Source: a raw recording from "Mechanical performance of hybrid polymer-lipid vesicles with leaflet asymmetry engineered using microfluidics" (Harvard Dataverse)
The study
The authors use microfluidics to make giant vesicles from the phospholipid DOPC, the synthetic block copolymer PEG-b-PLA, or both, with the two membrane leaflets of the same or different composition. They measure membrane stretching by micropipette aspiration and lateral lipid mobility by photobleaching.

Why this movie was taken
It is one recording from the aspiration tests, which compare the mechanics of membranes of different compositions. It shows a DOPC vesicle (composition taken from the file name); it is a cell-free model membrane and nothing in it is alive. Single greyscale bright-field view, with no fluorescent marker; the glass pipette enters from the right. The protocol raises suction in increments (controller range 0-25 mbar), but the pressures and step times here are unknown. Pixel size, frame interval and real start and end times are also unknown. The 131 frames are every third frame of a compressed 391-frame video, with one fixed contrast. The source appears to repeat frames for uneven lengths, so pauses and jumps may not reflect real timing, and brief events may be missed.

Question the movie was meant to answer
How does a DOPC vesicle, including the part of its membrane inside the pipette, respond to stepwise suction?

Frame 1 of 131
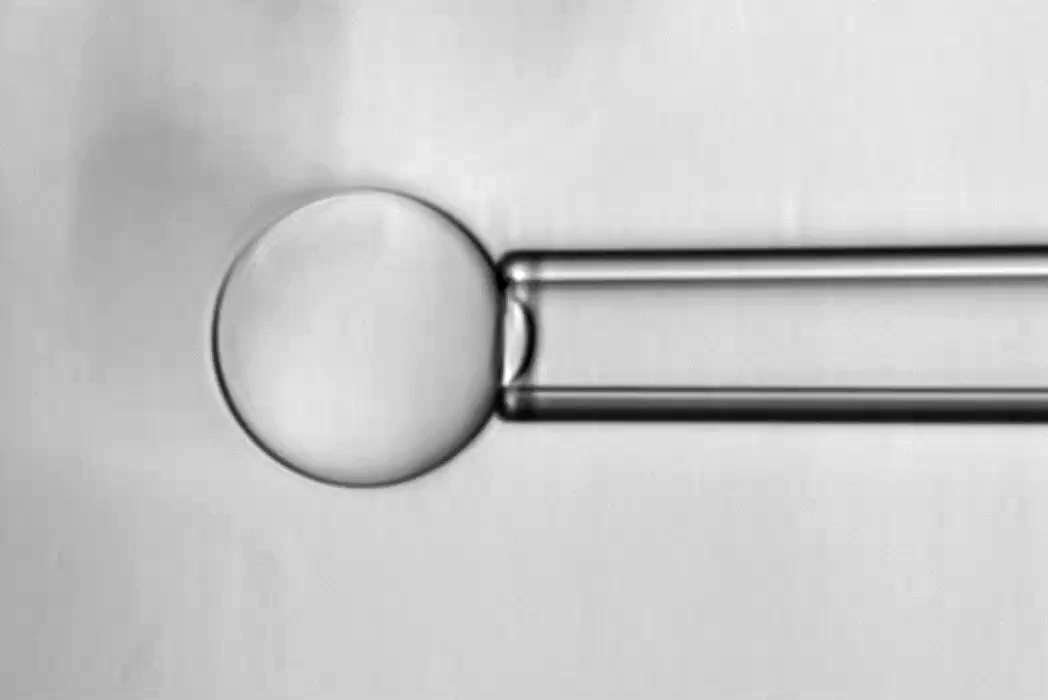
The vesicle is a closed shell of DOPC, a fluid bilayer a few nanometres thick, wrapped around a watery interior; no cytoskeleton, pump or metabolism can respond, so its behaviour comes from the membrane and the solution it encloses. We see it because light refracts at its edge, not because the bilayer itself is resolved. Suction lowers the pressure in the glass pipette and pulls a patch of membrane inward, which sets up a tension that spreads through the whole fluid sheet. In other aspiration work on lipid vesicles, low tension first smooths out thermal undulations, and higher tension then spreads the lipids apart, until the bilayer usually ruptures at an area strain of only a few percent [PMC8564416, PMC4813965]. Because water crosses slowly and trapped solutes hold the volume nearly fixed, any lengthening of the aspirated tongue reports area drawn from hidden folds or gained by stretching.

The vesicle is already captured and seated against the pipette mouth, and its outer body is round and smooth, with no visible folds. Only a shallow cap, less than a hemisphere, bulges into the bore, so suction is probably still low and little spare membrane has been drawn in. One frame can show neither the tension nor whether the membrane flickers.

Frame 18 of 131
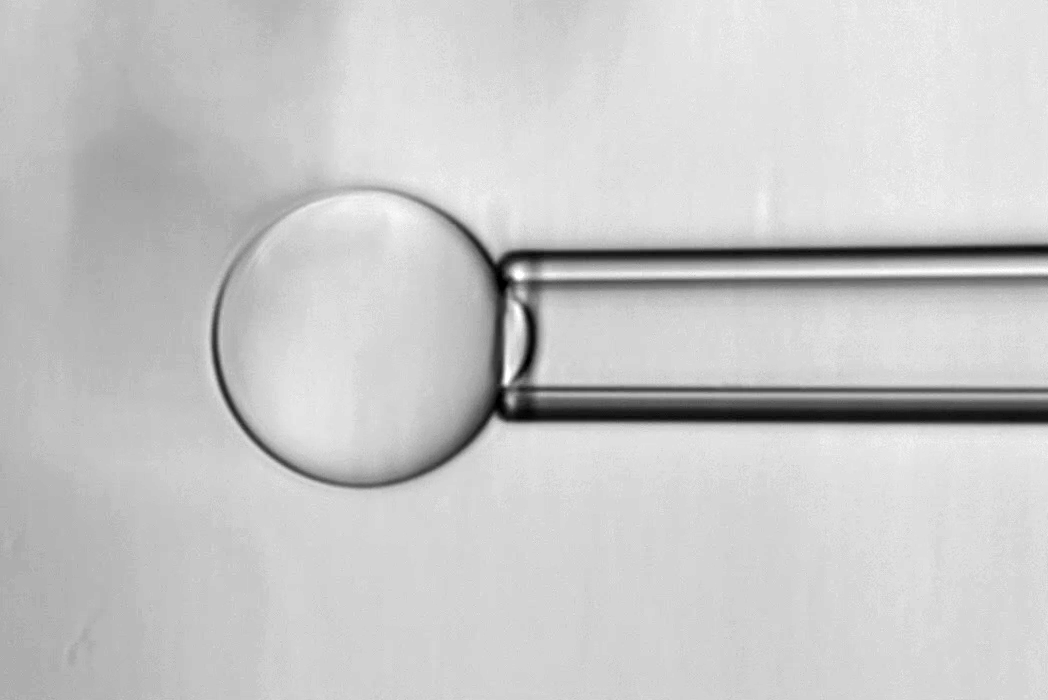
The DOPC membrane is holding a steady mechanical balance: the cap in the bore keeps its depth and the outer body its round outline, so no measurable area has moved into the pipette. The cap curves more tightly than the body under what should be one shared tension, which fits a bore pressure below that of the bath, with tension in the curved membrane carrying the difference.

A fluid bilayer has no fixed network to lock its shape, so a stable cap suggests that suction is roughly constant and that tension has already evened out across the sheet. There is no sign of slow creep, or of the volume loss a leaking pore would cause. A small pressure step could still go unnoticed if it only smoothed fluctuations too fine to resolve. The hold is not simply a repeated frame, because a faint speck in the bath keeps drifting past while the membrane stays put, although its length in seconds is unknown.

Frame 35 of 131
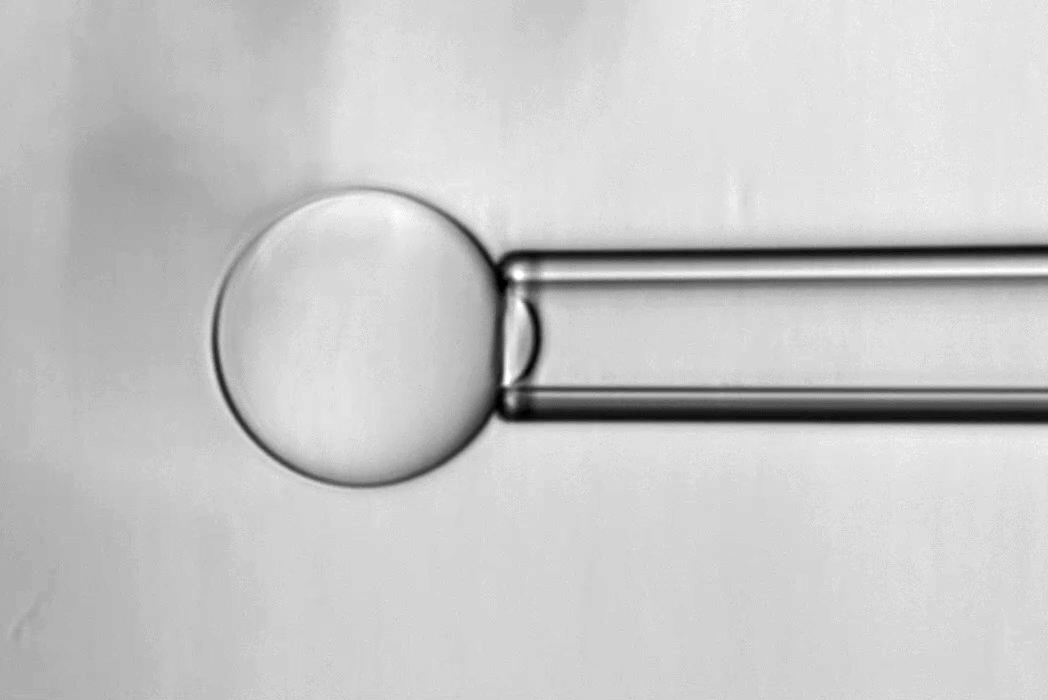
The DOPC membrane is now yielding slightly to the pipette. The cap advances a little deeper into the bore and bows more strongly, with most of the gain late in the interval, while the mouth seal stays in place and the outer body keeps its size within what can be resolved. The steady balance described earlier has therefore given way to a small inward displacement.

Suction has probably risen slightly. While the cap is shallower than a hemisphere, bulging further tightens its curvature, so the membrane can balance a larger pressure difference partly through shape, with less rise in tension than if the curvature were fixed. The little extra area needed could come from smoothing undulations too fine to see, perhaps with slight lipid spreading. Slow water loss, freeing membrane area at constant suction, is another possibility; so small a volume change would not show in the body's outline. The intact, round outline gives no sign of rupture.

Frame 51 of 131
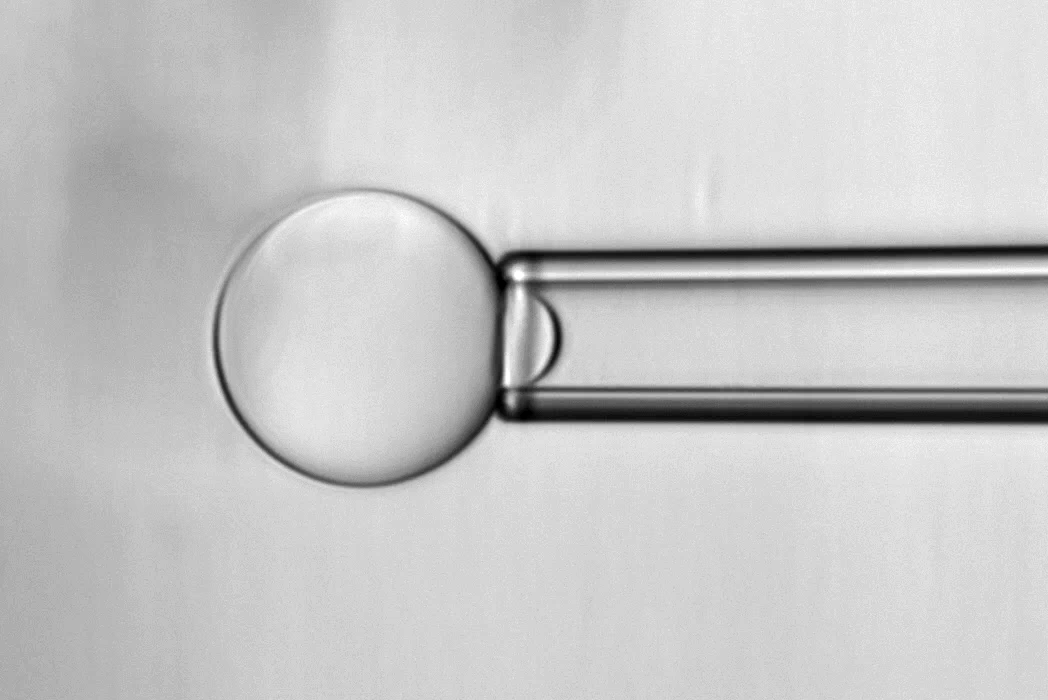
The DOPC membrane keeps feeding area into the pipette: the cap's advance about doubles in pace over the first few frames, then settles to a steady creep, reaches roughly half again its earlier depth, and never retreats. It is nearing a hemisphere, its rim meeting the glass just inside the mouth. Further bulging can therefore tighten its curvature little more, and extra suction must increasingly be carried by higher tension across the whole sheet.

From image proportions, and assuming fixed volume, the advance requires an apparent area gain of a little over one percent. The area probably comes from flattening of submicroscopic undulations together with lipid spreading, though the image cannot separate them.

The gradual advance suits several small suction rises. Water loss at constant membrane area would have shrunk the body's radius by about one percent in this interval; it shrinks by about 0.4 percent, close to what the solution moved into the bore accounts for, so water loss can be only a minor part. The smooth, intact outline shows no sign of rupture.

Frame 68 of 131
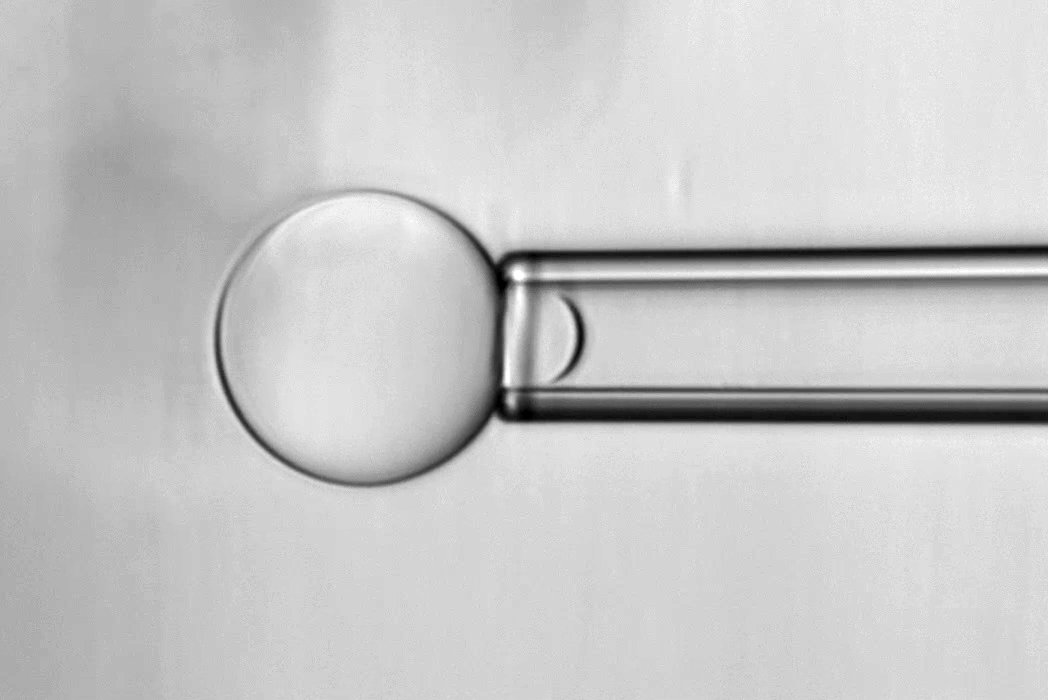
The DOPC vesicle has passed from bulging to forming a true tongue: a short cylinder of membrane now lines the bore behind a rounded cap, which moves inward steadily with little change in curvature. With the cap's radius set by the pipette, bulging no longer offsets added suction; if suction is rising, tension across the whole bilayer must rise nearly in proportion.

Assuming fixed volume, image proportions imply a further apparent area gain of roughly one and a half to two percent. Thermal undulations probably supply part of it, with lipid spreading taking a growing share as they flatten. The small, even advance argues against a large slack reservoir, which would be expected to run in quickly. The outer body's radius shrinks by about half a percent, close to the value for solution moving into the tongue at fixed volume and less than half that expected if water loss alone were freeing the membrane.

Fine suction increments therefore remain the likeliest cause, with any water loss a small addition. The membrane remains visibly intact.

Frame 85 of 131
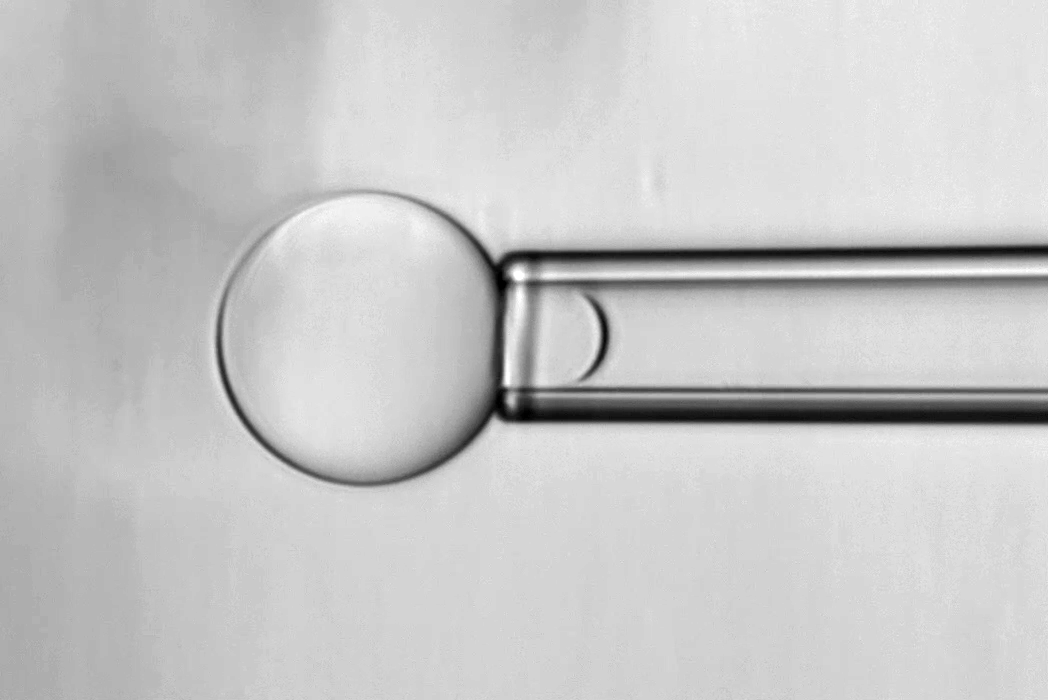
The DOPC bilayer keeps yielding at an almost even pace: the tongue's cap moves deeper by small increments, with no retreat, stall or sudden run-in, while its curvature stays set by the bore. The outer body's radius contracts by only another half percent, about as expected if it supplies the solution filling the longer tongue at nearly fixed volume.

Image proportions give roughly another two percent of apparent area, or about four to five percent since the first frame. Fluid lipid bilayers are generally reported to fail at or below a stretch of about five percent [PMC4813965], so either the membrane is nearing its limit or part of the gain is not stretching. Smoothed undulations probably account for some; water loss can add only a little, since on its own it would have shrunk the body about twice as much or more. If suction is rising, lipid spreading should now dominate, exposing more of the oily core to water and storing elastic energy. The intact outline shows no lasting rupture, but without pressure readings the stiffness cannot be calculated.

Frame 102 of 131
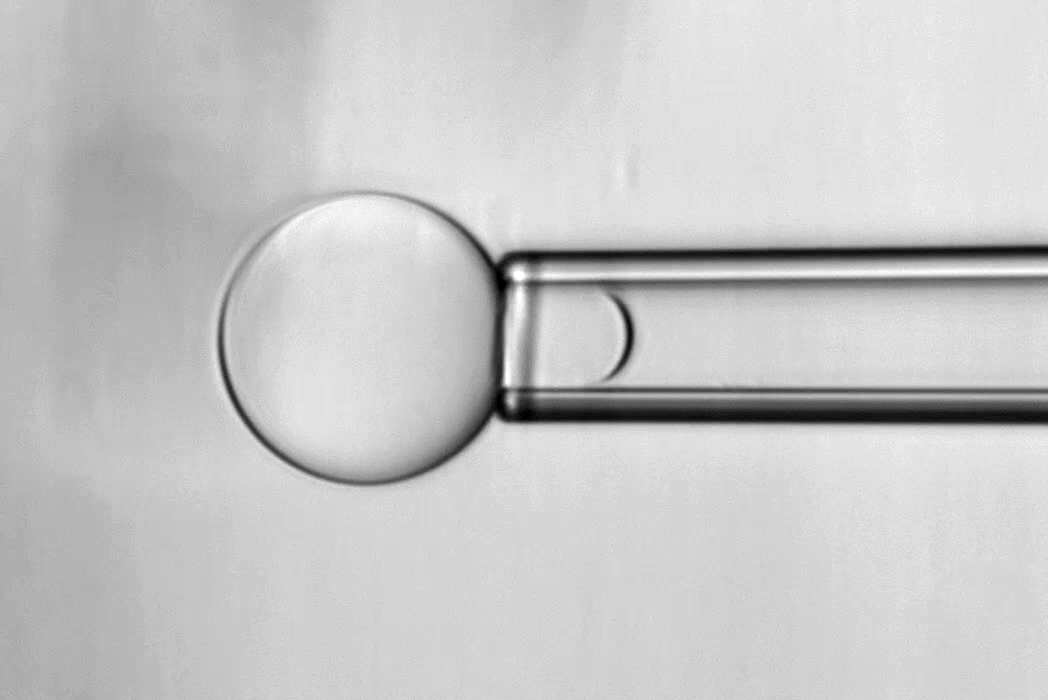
The DOPC vesicle keeps feeding membrane into the bore at almost the same pace: the tongue lengthens by about a quarter in small, even increments, with its rounded cap and mouth seal unchanged.

Image proportions give roughly another two percent of apparent area, or about five to seven percent in total; the range reflects how far the glass distorts the bore's width. That is at or above the few percent of true stretching that fluid lipid bilayers usually survive in other aspiration work, so lipid spreading alone probably does not explain all of it. Smoothed undulations could supply some, but they should give diminishing returns as tension rises, and the advance does not slow. A speck in the bath drifts at a nearly constant rate over the same frames, which suggests the even pace is real rather than a product of the frame sampling. If suction is rising evenly, this pace fits elastic stretching.

Since the first frame the outer body has shrunk by about 2 percent in radius. Lengthening by water loss at constant membrane area would have required about 5 percent, and transfer of solution into the tongue 1.5 to 2 percent, so the membrane's apparent area has really grown. The membrane remains visibly intact.

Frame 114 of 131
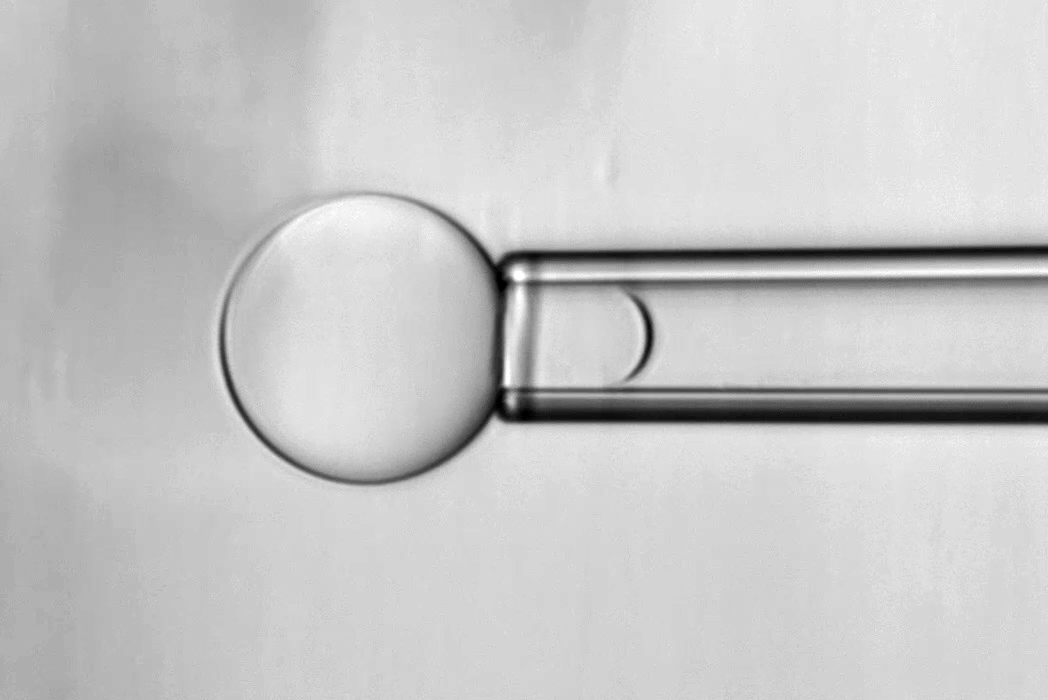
The DOPC membrane is still surrendering area to the pipette without failing. The tongue lengthens by roughly a sixth in small, even advances, at about its earlier pace or slightly faster, with no retreat or sudden run-in, and its cap stays rounded and sealed around the bore.

Image proportions imply about another one and a half percent of apparent area, or roughly six to eight percent in total. Such a gain in an intact vesicle further weakens the idea that lipid spreading alone supplies it. Smoothed undulations remain a candidate. Another is a hidden reserve: vesicles templated in microfluidics can retain excess lipid or solvent, which could feed the bilayer, though no pocket is visible here. Softening by solvent is less likely, because oil residues left measured stretching elasticity almost unchanged in emulsion-made POPC vesicles [PMC11365108].

The outer body has now lost about 2.6 percent of its radius since the start. That slightly exceeds the roughly 2 percent needed to fill the tongue and falls far short of the 6 to 7 percent that water loss at constant membrane area would need, so water loss is at most a minor contributor. A lasting pore should let solution escape and the body shrink markedly; neither it nor the tongue shows this.

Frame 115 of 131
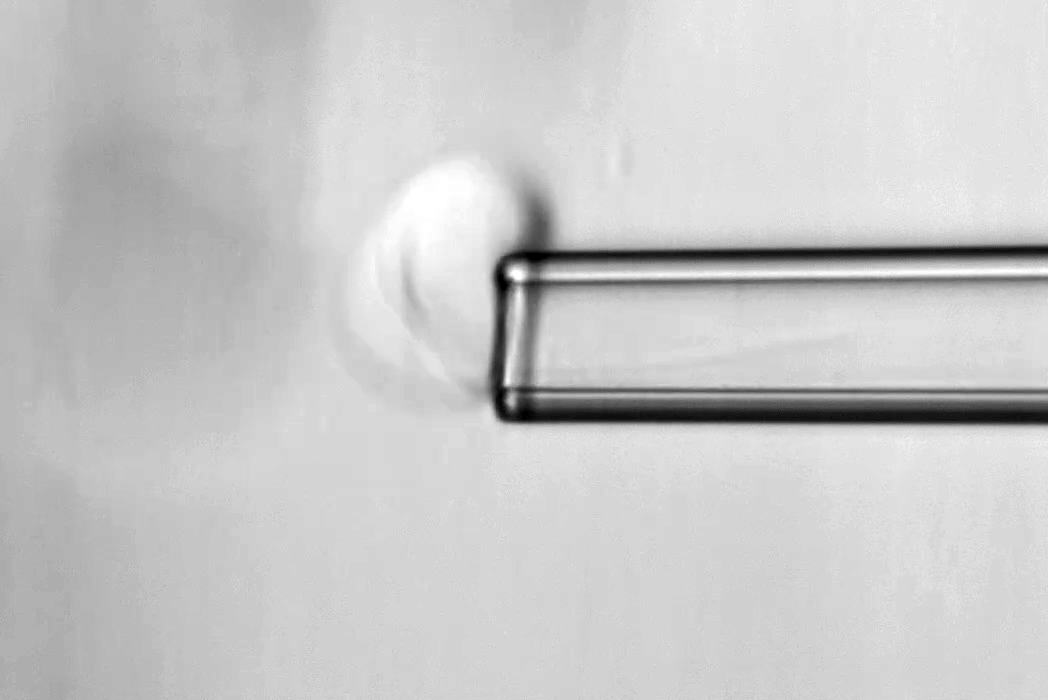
The DOPC bilayer has failed: within one sampled interval the vesicle's sharp outline and its tongue in the bore are both gone. Probably a thermally opened pore outgrew the size at which its edge energy could pull it shut, so membrane tension drove it wider, as in the standard account of vesicle rupture under tension [PMC9040846]. Continued suction would keep pulling on the opening shell rather than letting it relax and reseal. The pore itself was not captured, nor where it began.

A diffuse, refracting cloud now lies against the mouth where the body had been, probably released interior solution whose refractive index differs from the bath. Its blurred edges fit mixing, and the thin curved lines within could be membrane remnants or solution boundaries. Part of the contents has already rushed inward: both inner walls of the bore now show, along their whole visible length, the refraction seen before only where the tongue lay, and a faint oblique streak runs down the bore. Solution has thus probably travelled nearly two vesicle diameters beyond the mouth in one interval, hundreds of times faster than the tongue crept. The remaining cloud argues against the whole vesicle slipping intact into the pipette.

Abrupt lysis supports high tension by the end, but the apparent gain of six to eight percent remains an upper-end estimate, not proven lipid stretching.

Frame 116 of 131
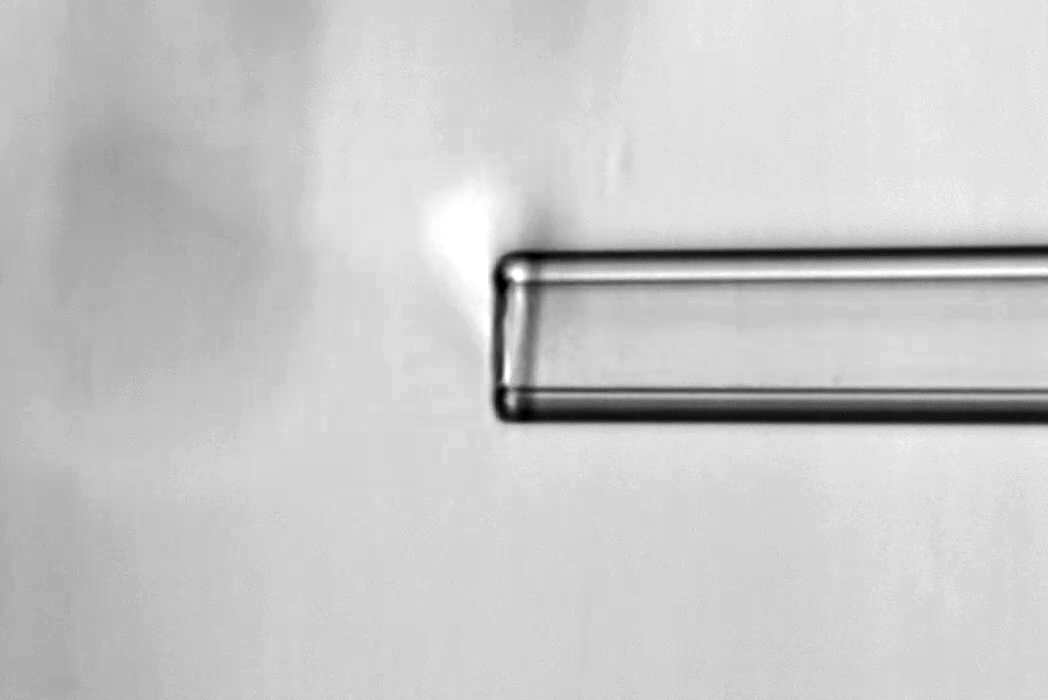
The ruptured vesicle's contents are draining into the pipette. The refracting cloud has shrunk to a small plume that tapers toward the mouth, its outer edge having retreated toward the glass by about a quarter of the vesicle's former diameter. Diffusion alone should spread and fade the cloud about its centre, and a speck in the nearby bath hardly moves in the same interval, so this one-sided retreat points to inward flow. The bore supports that reading: a layer of refracting solution now runs along one wall for its full visible length, on the same side as the plume, as expected when smooth flow carries fluid inward without much mixing. Suction is therefore probably still on: with no intact membrane plugging the bore, the pressure difference that once loaded the bilayer now drives fluid through an open tube.

The thin curved lines outside the mouth are gone, and so is the oblique streak in the bore. If those lines were membrane remnants, they were probably swept in or broken into pieces too small to see; if they were solution boundaries, flow and mixing have erased them. No smaller vesicle has resealed at the mouth or in the visible bore, which supports complete lysis rather than a transient pore. The uncertain timing prevents an estimate of flow speed.

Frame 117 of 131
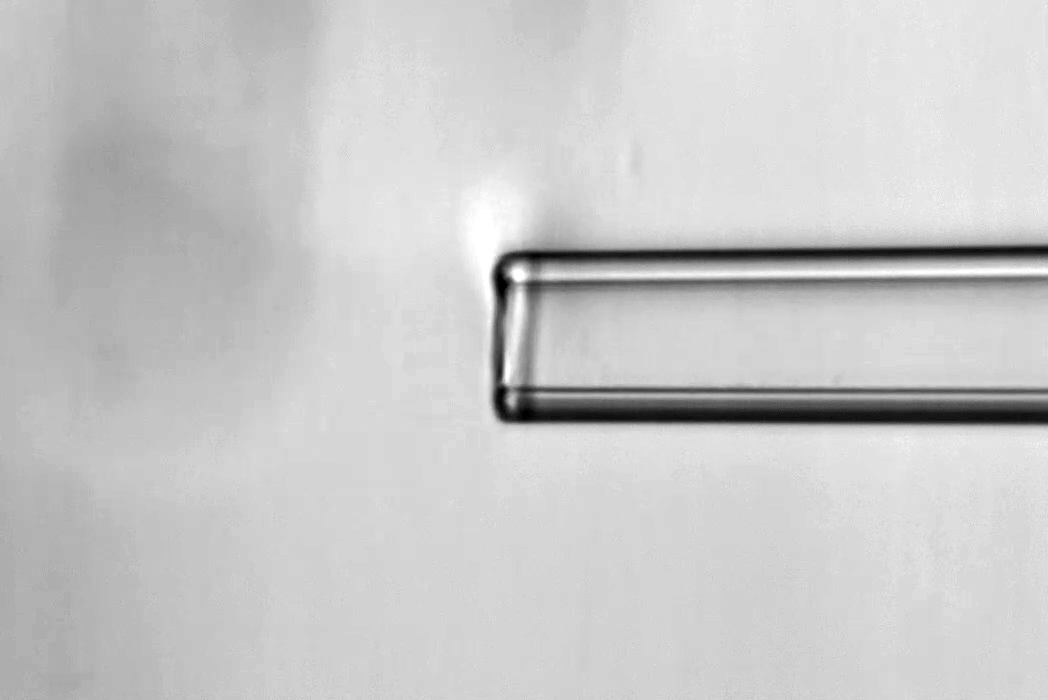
The last visible solution released from the DOPC vesicle is clearing, still partly into the pipette. The plume has shrunk to a smaller patch beside one lip, and its tail narrows toward the mouth. Inside the bore, the layer of vesicle solution along the near wall is still present but thinner and much weaker, as expected if suction keeps drawing from a source that is running out.

Suction is no longer the only flow. A faint speck outside the glass begins to shift along the pipette, away from the mouth. The plume moves the same way about three times as far, so bath drift can explain part of its displacement but not all of it.

The bore and mouth show no tongue, resealed vesicle or recognisable membrane fragment. Any surviving DOPC pieces are too small to see or have been carried away, so lysis still looks complete.

